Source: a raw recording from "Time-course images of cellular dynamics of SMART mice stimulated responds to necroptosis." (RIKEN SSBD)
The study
Primary peritoneal macrophages and embryonic fibroblasts from transgenic mice expressing SMART, an ECFP/Ypet FRET sensor built on an MLKL fragment, were filmed untreated or with cell-death stimuli, some with a RIPK3 inhibitor or on Ripk3 or Mlkl knockout backgrounds.

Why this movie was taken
It is the RIPK3-inhibitor condition, for comparison with untreated and BV6 + zVAD cells. Wild-type macrophages received 1 uM BV6 (IAP inhibitor), 20 uM zVAD (caspase inhibitor) and 5 uM GSK'872 (RIPK3 inhibitor); when, relative to this clip, is unknown. Widefield, 60x oil, 37 C; small crop enlarged 2x to 0.107 um/pixel. 120 frames at a listed 5 min interval (0 to 595 min, no timestamps to confirm it). Left: summed CFP + FRET fluorescence. Right: FRET/CFP ratio as hue, relative to bright pixels in the first two frames (blue 0.8 or less, cyan 0.95, green 1.1, yellow 1.25, red 1.4 or more); pixels too dim are grey. The ratio is designed to rise with RIPK3-MLKL activation. Hue is unreliable in dim areas and at moving edges; bleaching is uncorrected, and intensities appear rescaled, so small changes are uncertain.

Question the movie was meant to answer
With RIPK3 inhibited, do the FRET/CFP ratio and the cells' appearance change over time under BV6 + zVAD, and if so how?

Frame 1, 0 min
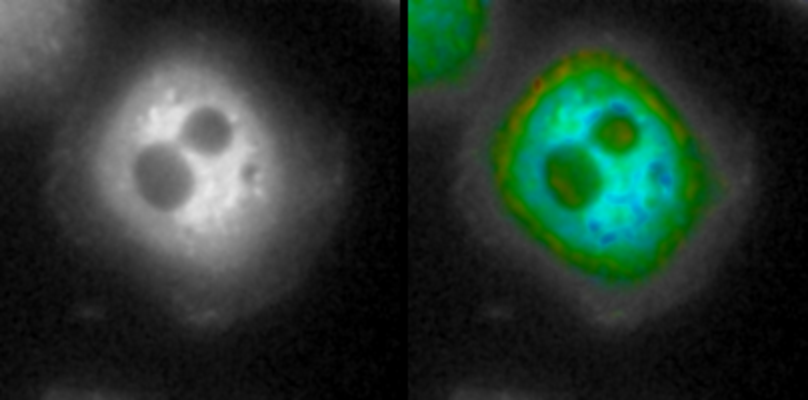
This is a living peritoneal macrophage, well spread and intact, carrying SMART in its cytoplasm. A thick cell body about 20 µm across grades into a thin, dim, ruffled skirt of lamella, and parts of neighbouring cells lie at the margins. Two smooth compartments, about 7 and 5.5 µm across, exclude most of the sensor. They are probably two nuclei, since nuclei in untreated SMART macrophages exclude the sensor in the same way, although a large vacuole could look similar. The smaller dark spot near the cell's edge is probably a vacuole, and the bright granules around it may be vesicles or autofluorescent lysosomes.

In other work, BV6 removes the IAPs that restrain RIPK1, and zVAD blocks the caspase-8 that would otherwise cut RIPK1 and RIPK3. RIPK3 can then phosphorylate MLKL, which oligomerises and permeabilises the plasma membrane. SMART's MLKL fragment is designed to report that step as a rising FRET/CFP ratio, and GSK'872 abolished the rise of a SMART prototype in L929 cells given TNF and zVAD (PMC6203740). The test here is whether the ratio stays low and the membrane holds.

At the start the bright cytoplasm has a low ratio and the cell shows no swelling or leakage, consistent with an inactive pathway. The higher ratio at the rim and over the dim compartments also occurs in untreated macrophages, so it probably reflects weak signal rather than local MLKL activation.

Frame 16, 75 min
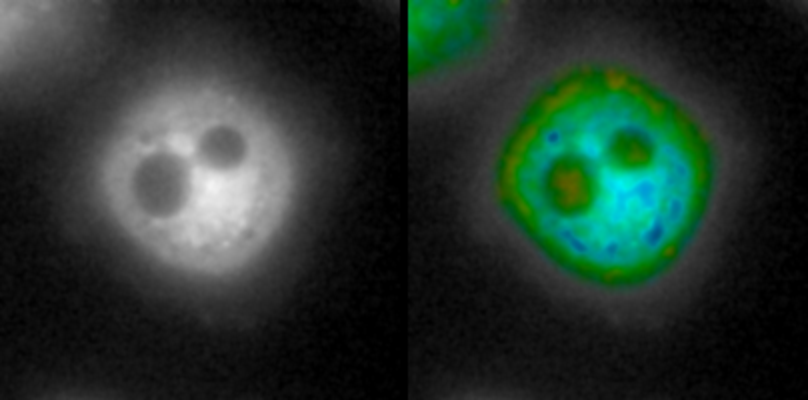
The macrophage stays alive and active, with no sign that the necroptotic switch has been thrown. Its cytoplasm keeps the same low FRET/CFP ratio, so SMART reports no detectable MLKL activation. It also retains the sensor and neither balloons nor blebs, so the plasma membrane is evidently still sealed. This fits RIPK3 being blocked by GSK'872, but 75 min may simply be too early for the death stimulus to act, so it does not yet show protection.

The cell is still remodelling. Its thin skirt ruffles vigorously at 5-15 min, with folds appearing on different flanks from one frame to the next, then becomes less distinct from 25 min on, while the cell body changes outline and ends up rounder. This is probably ordinary actin-driven lamella turnover with some retraction, though a focus change could also hide so thin a layer. The small vacuole near the edge is gone by 10 min and the granules keep rearranging, as expected of endolysosomal traffic. The two large compartments keep their approximate size and stay side by side, which modestly favours nuclei over vacuoles.

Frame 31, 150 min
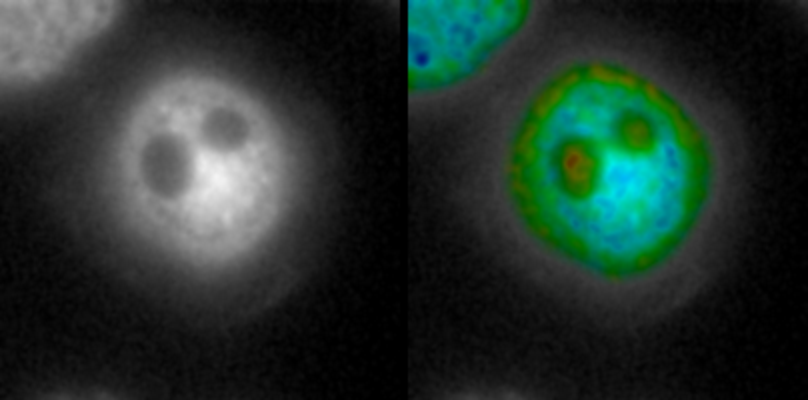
The macrophage still holds the necroptotic pathway off. SMART's FRET/CFP ratio stays low through the thick cytoplasm, the sensor is retained, and the cell body narrows slightly rather than swelling. MLKL pores would be expected to let in water and release the sensor, so the membrane is evidently intact. The result fits RIPK3 inhibition, but without the timing of stimulation it cannot yet be credited to GSK'872.

The neighbour advances toward this cell, or comes better into focus, and from about 110 min its ratio reads lower, not higher. More of its thick cytoplasm is now sampled, which supports the earlier view that high ratios at dim rims are not MLKL activation.

The faint skirt is still present and ruffles again in a burst at 120-130 min, with an arc, then small folds, then a ragged fold on successive flanks, and a curved edge at 150 min. The earlier loss of distinctness was therefore not full retraction. Continued ruffling probably means that actin remains dynamic. Small vacuoles come and go, while the two large compartments persist, still most likely nuclei.

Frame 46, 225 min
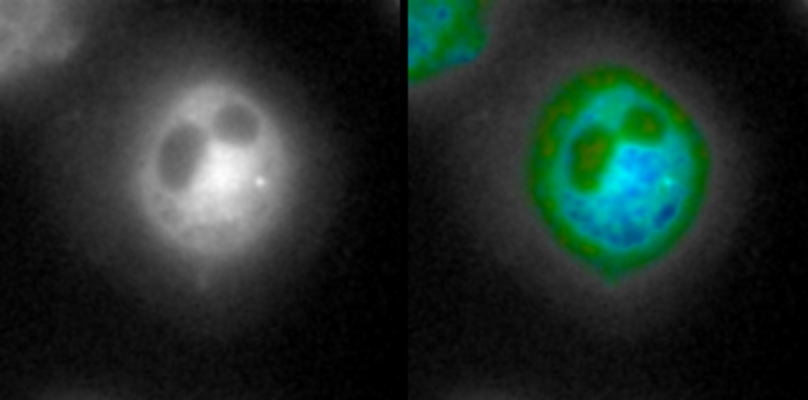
The macrophage still keeps MLKL off. SMART's ratio stays low through the thick cytoplasm and drifts slightly lower from about 180 min. That is the opposite of activation, and uncorrected YPet bleaching could explain it. The sensor is retained, so the plasma membrane still appears sealed.

The cell remains motile. Folds rise on the skirt at 155-160 min, on another flank at 175 min and briefly toward the neighbour at 180 min, with only faint edges after that. Between 210 and 225 min the body contracts by nearly 2 µm in both length and width, and draws out a small point at one end, probably where it is still attached. Actomyosin contraction is a likely cause, though a focus shift could contribute. Contraction alone does not exclude necroptosis: a BV6 + zVAD macrophage filmed without the inhibitor shrank to about half its area as its ratio began to climb. Here no rise accompanies it.

The larger compartment tilts and lengthens beside its partner, as a deformable nucleus would when the body narrows. A compact bright granule, distinct from about 215 min, may be a lysosome or sensor aggregate. The neighbour pulls back, and its higher reading follows thinner, dimmer cytoplasm.

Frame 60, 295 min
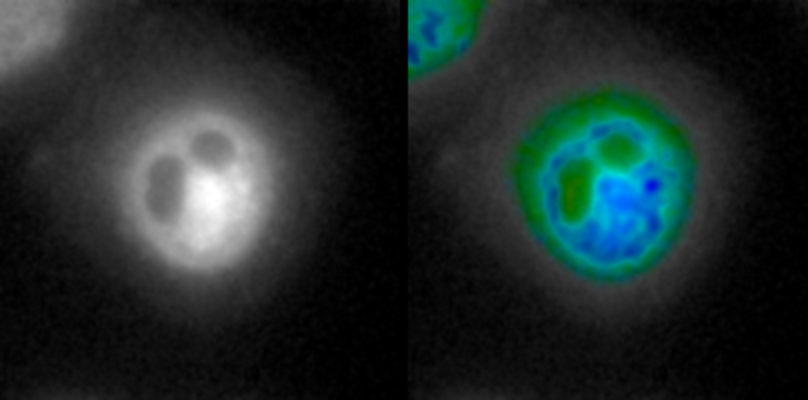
The macrophage still shows no MLKL activation, and its actin machinery is clearly working. SMART's FRET/CFP ratio sinks further across the cytoplasm through the interval. The rim and the neighbour shift the same way, so a shared cause such as YPet bleaching is more likely than a signalling change in this cell. Ripk3-knockout macrophages given BV6 + zVAD drift down too, so the fall needs no change in RIPK3 activity. The drift could mask a small rise, but not a strong one. The sensor is retained, so the membrane appears sealed.

Ruffling resumes and moves around the skirt: a crisp fold rises at 240 min, another farther round at 245 min, then more at 250, 260 and 270 min, the last back near the first site. The drawn-out point is gone by 235 min, probably because an attachment released. The body then rounds, and between 290 and 295 min it compacts by about 1.5 µm, without ballooning.

The larger compartment swings upright and becomes narrower and slightly indented by 295 min, consistent with a pliable nucleus. The bright granule shifts position and at times disappears, probably through vesicle transport or movement out of focus.

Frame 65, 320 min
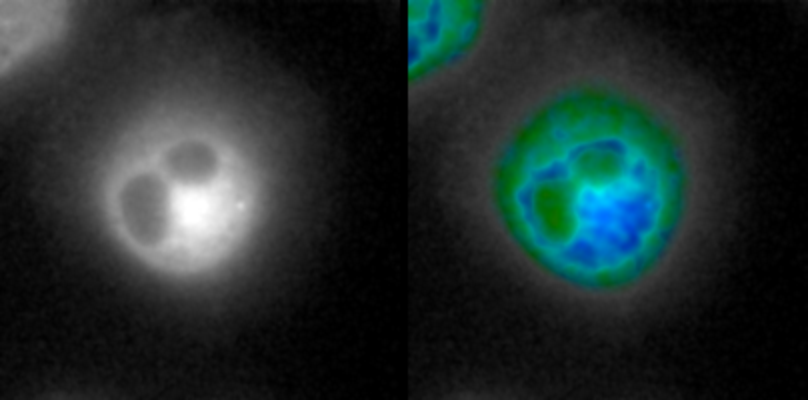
The macrophage still shows no sign of MLKL activation and keeps reshaping reversibly. SMART's FRET/CFP ratio stays low in the thick cytoplasm, with no clear further decline. The wider, higher-reading margin beyond the smaller compartment at 320 min lies in dim cytoplasm, so it probably reflects spreading or defocus rather than a local signal.

The body shifts about 2 µm toward the flank holding the larger compartment. It briefly tapers at one end at 310 min, rounds again by 315 min, and finishes less than 1 µm broader than at 295 min. So small a broadening is more like relaxation or a focus change than swelling, since the sensor is retained and no bleb appears. The larger compartment loses its indentation by 300 min. Both compartments look smaller and blurrier at 310 min, then broader again, which fits pliable nuclei tilting or shifting in focus better than progressive swelling.

The brightest cytoplasm stays nestled between them, probably where the cell is thickest. A granule near the edge, diffuse at 300-305 min, becomes sharp at 315 min, consistent with a vesicle entering focus.

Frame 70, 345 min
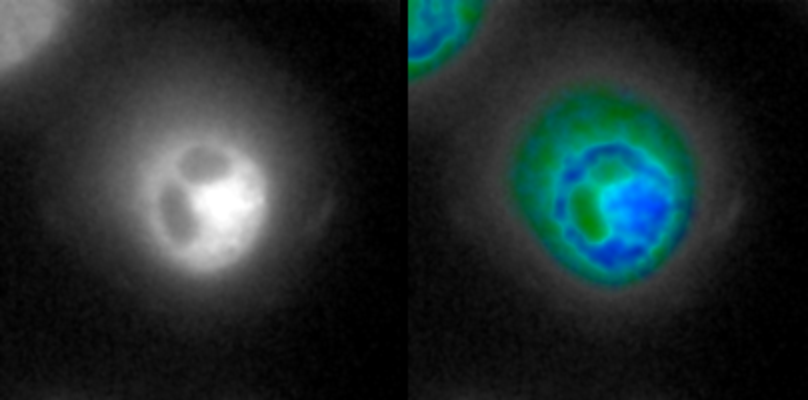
The macrophage contracts and shifts its bulk to one side, with no sign of MLKL activation. The flank holding the larger compartment draws inward, mostly by 335-340 min, taking the body from roughly 17 to 15 µm across. The opposite edge holds or moves slightly outward, and the brightest cytoplasm gathers against it. On that same side the skirt shows a faint edge at 335 min and a distinct ruffle by 345 min. This probably reflects actomyosin contraction on one flank with actin protrusion on the other, though tilt or defocus may exaggerate the narrowing.

SMART's FRET/CFP ratio stays low in the thick cytoplasm and the sensor is retained, so the membrane appears sealed. The broader, higher-reading margin lies over dim signal where the body withdrew. Shrinkage alone might suggest apoptosis, or the contraction seen at the onset of necroptosis in an uninhibited BV6 + zVAD cell. Caspases should be blocked, no blebs or fragments appear, and the ratio does not rise.

The larger compartment narrows and tilts, smallest at 340 min, then partly recovers. A turning nucleus would do this, although a vacuole remains possible.

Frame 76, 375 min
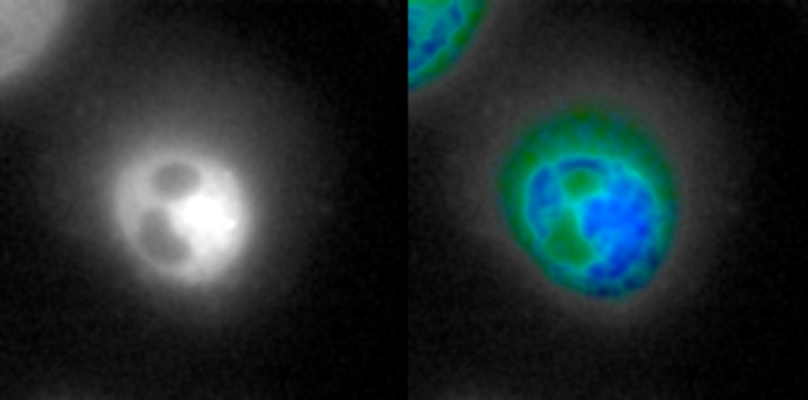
The macrophage reverses its polarity: after drawing in the flank that holds the larger compartment, it moves back toward that side. The ruffle on the opposite side is gone by 350 min, and a short fold rises in the skirt beyond the larger compartment at 355 min. From 350 to 375 min the body's centre then travels almost 3 µm toward that flank, with the opposite edge pulling back. The body itself widens only slightly, from about 15 to 16 µm by 370 min. Actin protrusion has probably switched sides and the cell has followed, although one ruffle cannot prove it led the movement. Renewed protrusion and movement also argue against the earlier shrinkage being an apoptotic collapse.

SMART's FRET/CFP ratio stays low in the thick cytoplasm, and reads low across more of the re-extended flank. The sensor is retained without blebs, so there is still no sign of MLKL activation or membrane rupture.

The larger compartment widens again from 360 min, tilts and becomes bent by 375 min, as a pliable nucleus could when space returns, though a vacuole remains possible.

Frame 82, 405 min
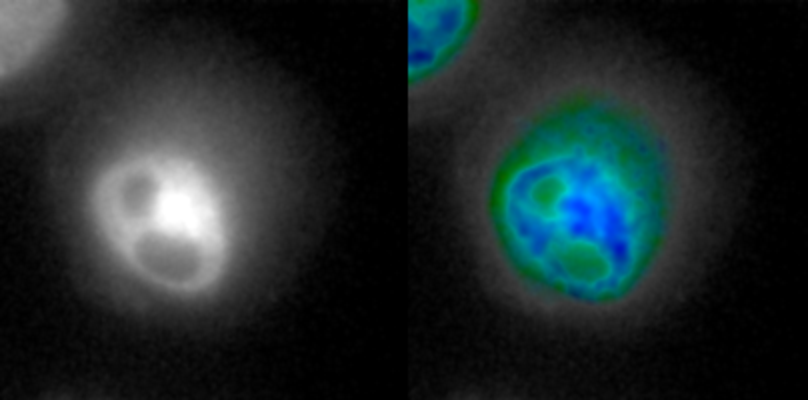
The macrophage keeps shifting its bulk toward the flank it had re-extended, and still shows no MLKL activation. The body stays nearly in place until 395 min. Then that flank advances and the opposite edge withdraws, displacing the body about 1.5-2 µm by 405 min with its width almost unchanged. Advance on one side matched by withdrawal on the other is more like actin-driven repositioning than swelling. The softer outlines at 380-395 min probably reflect focus.

The two large compartments turn by roughly 40° as a pair, in two stages: about 15° by 385 min while the body is still, and about 20° after 395 min as it moves. The smaller swings toward the advancing flank while the larger comes to lie crosswise at one end. The first stage suggests that the pair is turned from inside the cell rather than only carried by its outline. The larger loses its bend and is a smooth oval by 400 min, and the smaller narrows. Pliable nuclei moved by cytoskeletal forces could do this, though tilt contributes and vacuoles remain possible.

SMART's FRET/CFP ratio stays low in the thick cytoplasm, and the sensor is retained without blebs, so the membrane appears sealed.

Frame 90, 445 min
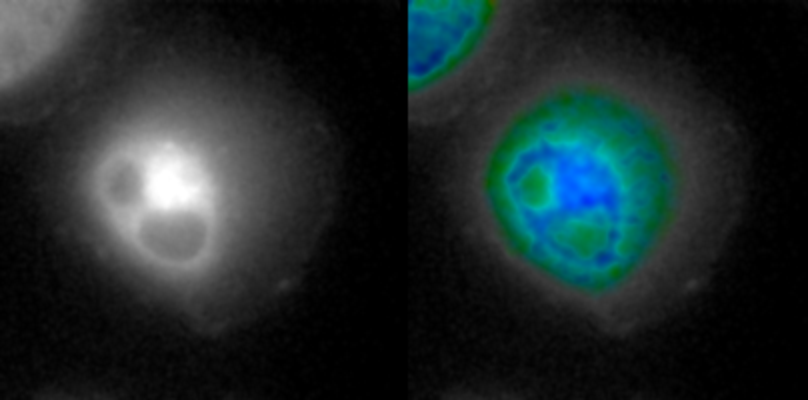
The macrophage ruffles vigorously and then moves its body a short way, still without MLKL activation. A crisp fold rises in the skirt beyond the larger compartment at 420 min and shortens by 425 min. At 430 min the clearest edge lies on the flank beside the brightest cytoplasm, so actin-driven protrusion is probably moving around the margin. The body stays nearly in place until 430 min, then shifts about 2 µm toward the neighbour by 445 min. The skirt holds a small point behind it, perhaps an attachment, while the neighbour edges closer, though contact is not evident.

The cytoplasm gathers into a bright mass between the two compartments and thins around them. The larger compartment becomes rounder, which could be a nucleus tilting, though slow vacuole growth is not excluded.

SMART's FRET/CFP ratio stays low in that mass, and the higher-reading margin lies over dim cytoplasm. With the sensor retained and no ballooning, the membrane appears sealed.

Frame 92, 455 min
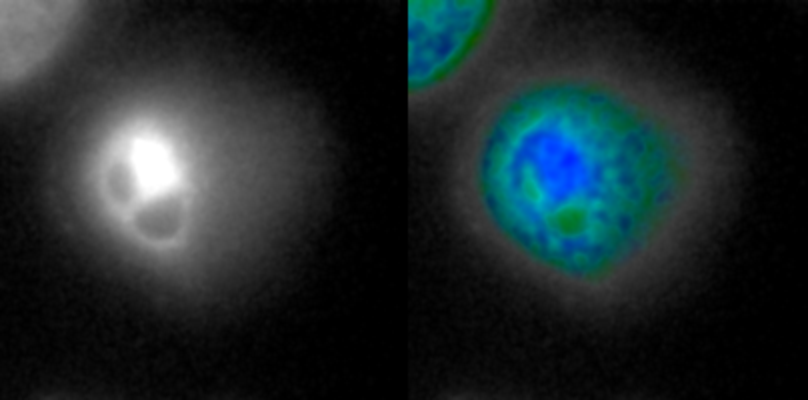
The macrophage draws its thick central cytoplasm together and carries it toward the neighbour while its skirt stays spread, and still shows no MLKL activation. The body's centre moves about 2 µm, and its bright part narrows by about 1-1.5 µm to 12 µm, mainly by withdrawal of the flank facing the broad skirt. Short folds roughen that skirt's far margin at 450 min, and the small trailing point has gone, probably through release of an attachment. By 455 min the folds have faded. Actomyosin contraction with brief actin ruffling could explain this, but the softer margin suggests that a focus change or cell rounding contributes.

Both large compartments look smaller together, the larger falling from roughly 8 to 6 µm across. This weakens the possibility of slow vacuole growth raised at 445 min. Nuclei tilting, being squeezed or leaving focus would fit, although vacuoles losing fluid cannot be ruled out.

SMART's FRET/CFP ratio falls slightly further in the bright mass, the wrong direction for activation and possibly due to thickness or bleaching. The sensor is retained without blebs, so the membrane appears sealed.

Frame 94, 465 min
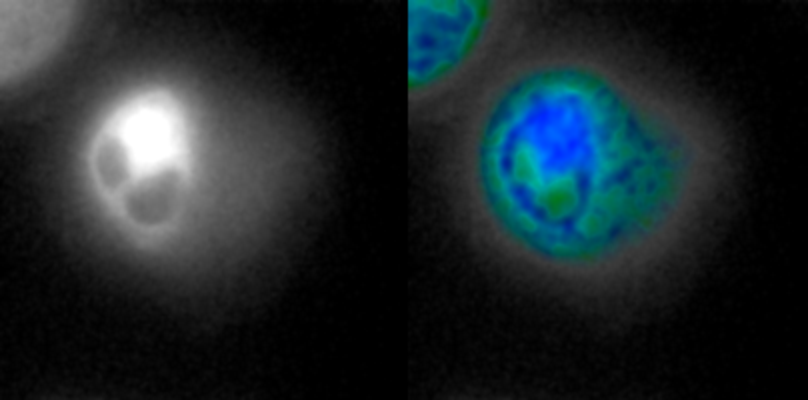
The macrophage keeps pushing its thick cytoplasm toward the neighbour, still with no sign of MLKL activation. The body lengthens modestly over both 5 min steps and advances about 2-3 µm at the end away from the larger compartment, while its width hardly changes. The faint skirt on the opposite flank becomes slightly dimmer and less extensive. Cytoplasm is probably being redistributed by actomyosin forces rather than gained by swelling, although refocusing onto a thicker cell could contribute.

Both large compartments broaden again and shift with the mass, the larger regaining about 7 µm. Their reversible, joint shrinkage and recovery fits nuclei tilting or changing focus better than fluid loss or steady vacuole growth, without excluding vacuoles.

SMART's low FRET/CFP ratio now covers more of the cell as the thick cytoplasm spreads. With the sensor retained and no blebs, the membrane still appears sealed.

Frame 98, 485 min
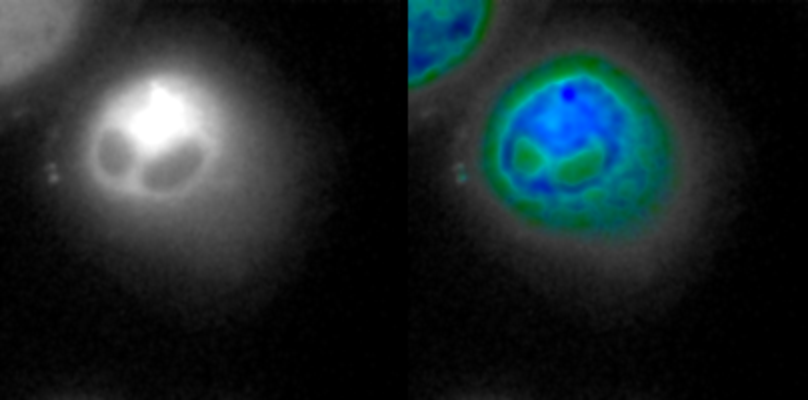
The macrophage rounds up by redistributing its cytoplasm, again without sign of MLKL activation. The end holding the larger compartment withdraws, fastest after 475 min, shortening the body from about 17.5 to 15 µm, while the flank beside the broad skirt moves outward and widens it from about 14.5 to 16.5 µm. Opposed changes in length and width fit cortical contraction and repositioning better than osmotic swelling.

The larger compartment swings toward the broad skirt and becomes a smooth, elongated oval, while the smaller grows rounder. Pliable nuclei carried and reshaped by the cytoskeleton would do this, although vacuoles remain possible.

SMART's FRET/CFP ratio stays low in the thick cytoplasm, and the higher rim is dim. A granule at its tip, sharp by 485 min, reads lower still, perhaps an acidic lysosome quenching YPet or CFP-channel autofluorescence. Two specks appear beyond the smaller compartment at 485 min and could be vesicles or shed material. The cell retains its sensor, so they do not indicate rupture.

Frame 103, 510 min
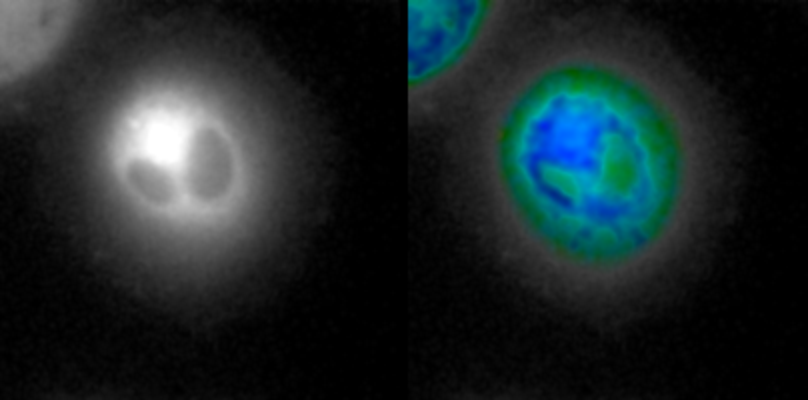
The macrophage re-centres its body over its skirt and still shows no sign of MLKL activation. The thick cytoplasm moves about 3 µm away from the neighbour, mostly after 490 min. A brief fold crosses the skirt margin on the neighbour's side at 500 min, with a fainter one farther round at 505 min, so actin-driven ruffling probably continues as the cortex repositions the body.

The compartment pair turns about 30°, and the larger swings nearly upright, lengthening to about 9 µm by 510 min. It looks bigger than at 485 min, but its earlier size changes reversed, so a turning or flattening nucleus remains likelier than vacuole swelling.

The two specks approach the body by about 3 µm by 490 min, stay at its edge, and are no longer distinct by 510 min. Inward transport through the thin skirt, or uptake of debris, fits better than material being shed.

SMART's FRET/CFP ratio stays low in the thick cytoplasm, and with the sensor retained and no blebs, the membrane appears sealed.

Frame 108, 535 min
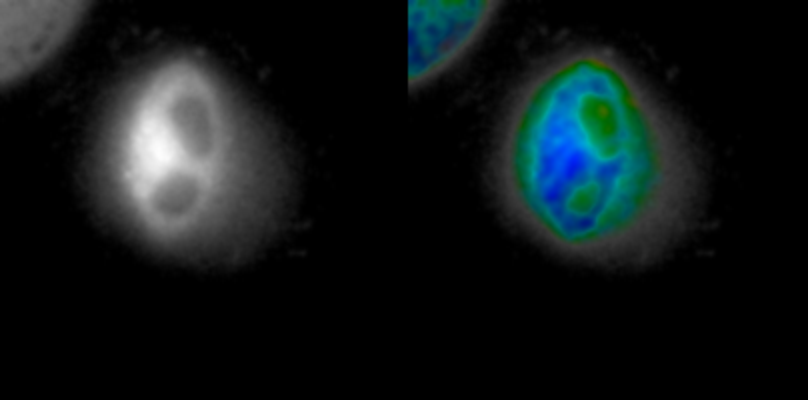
The macrophage elongates and turns its contents into line, with no clear sign of MLKL activation. Between 510 and 530 min the thick body narrows from about 16 to 14 µm across and lengthens from about 17 to 18.5 µm. The compartment pair swings roughly 60° to lie nearly end to end along the new axis by 535 min. Flank contraction with cytoskeletal traction on two pliable nuclei would explain this, and the larger compartment does not keep growing.

The outer skirt disappears from view at 535 min, but this is not evidence of retraction. The neighbour and most of the skirt lose a similar amount of signal in that one step, which is what a change in the subtracted background would do, and it would hide a layer this dim. The skirt was still spread at 530 min, with small specks at its margin. The short specks around the former margin at 535 min could be the tips of folds, retraction fibres or shed remnants.

SMART's FRET/CFP ratio stays low in the thick cytoplasm. The higher readings in the larger compartment and at the rim coincide with this step, and the neighbour shifts too, so they are poor evidence of signalling. The body still holds its sensor without ballooning, which argues against rupture.

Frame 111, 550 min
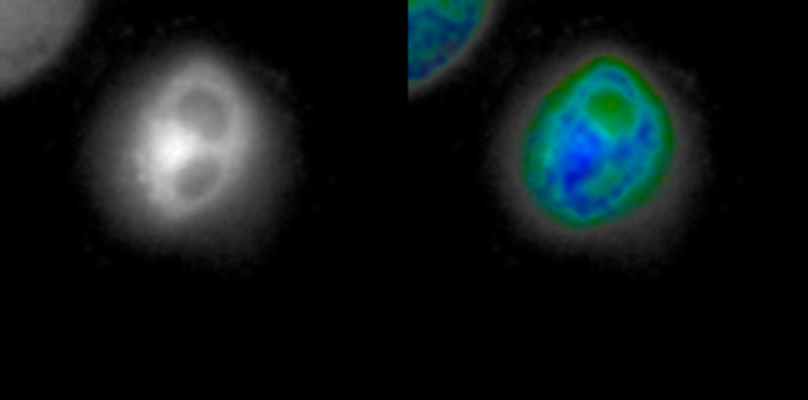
The macrophage relaxes from its elongated shape and rounds up again, with no sign of MLKL activation. Its thick body shortens from about 19 to 17.5 µm while widening from about 13.5 to 15 µm, mostly on the flank that had been drawn in. These opposed changes suggest easing of flank contraction rather than swelling, although the softer outline means defocus or a taller cell may contribute.

The larger compartment broadens by 540 min and is nearly round, about 6-7 µm, by 550 min, while the smaller keeps its size. One pliable nucleus tilting or regaining space would explain this better than both taking up water.

The outer skirt does not reappear, and the neighbour also stays dim, as a lasting change in background subtraction would leave them, so the skirt cannot be followed here. Small specks come and go around the margin and may mark where it still lies.

SMART's FRET/CFP ratio stays low in the brightest cytoplasm. The higher reading over the smaller compartment largely fades, and sensor-poor nuclei read high in untreated macrophages too, so neither compartment points to signalling. With the sensor retained and no blebs, the membrane appears sealed.

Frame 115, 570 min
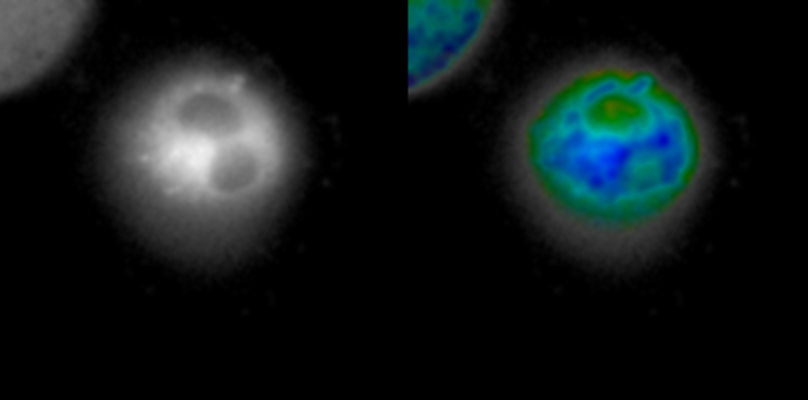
The macrophage continues to round up and turn its contents, then raises a small surface projection, still without sign of MLKL activation. Its body shortens steadily from about 20 to 18 µm while widening from about 18 to 20 µm, measured to the dim rim. These opposed changes again suggest cortical relaxation and redistribution of cytoplasm rather than swelling.

The compartment pair turns about 30°, mostly after 560 min, as the smaller swings several micrometres toward the flank away from the brightest cytoplasm. The larger flattens crosswise against the cell edge, to about 7-8 by 5 µm. Pliable nuclei moved by the cytoskeleton would do this.

At 570 min a short, crisp projection appears beside the larger compartment. It is probably an actin-rich fold, though a small bleb is possible. Its FRET/CFP ratio is low, as in the thick cytoplasm. The slightly higher reading over the larger compartment lies in weak signal and is absent from the brighter cytoplasm around it. The sensor is retained without ballooning, so the membrane appears sealed.

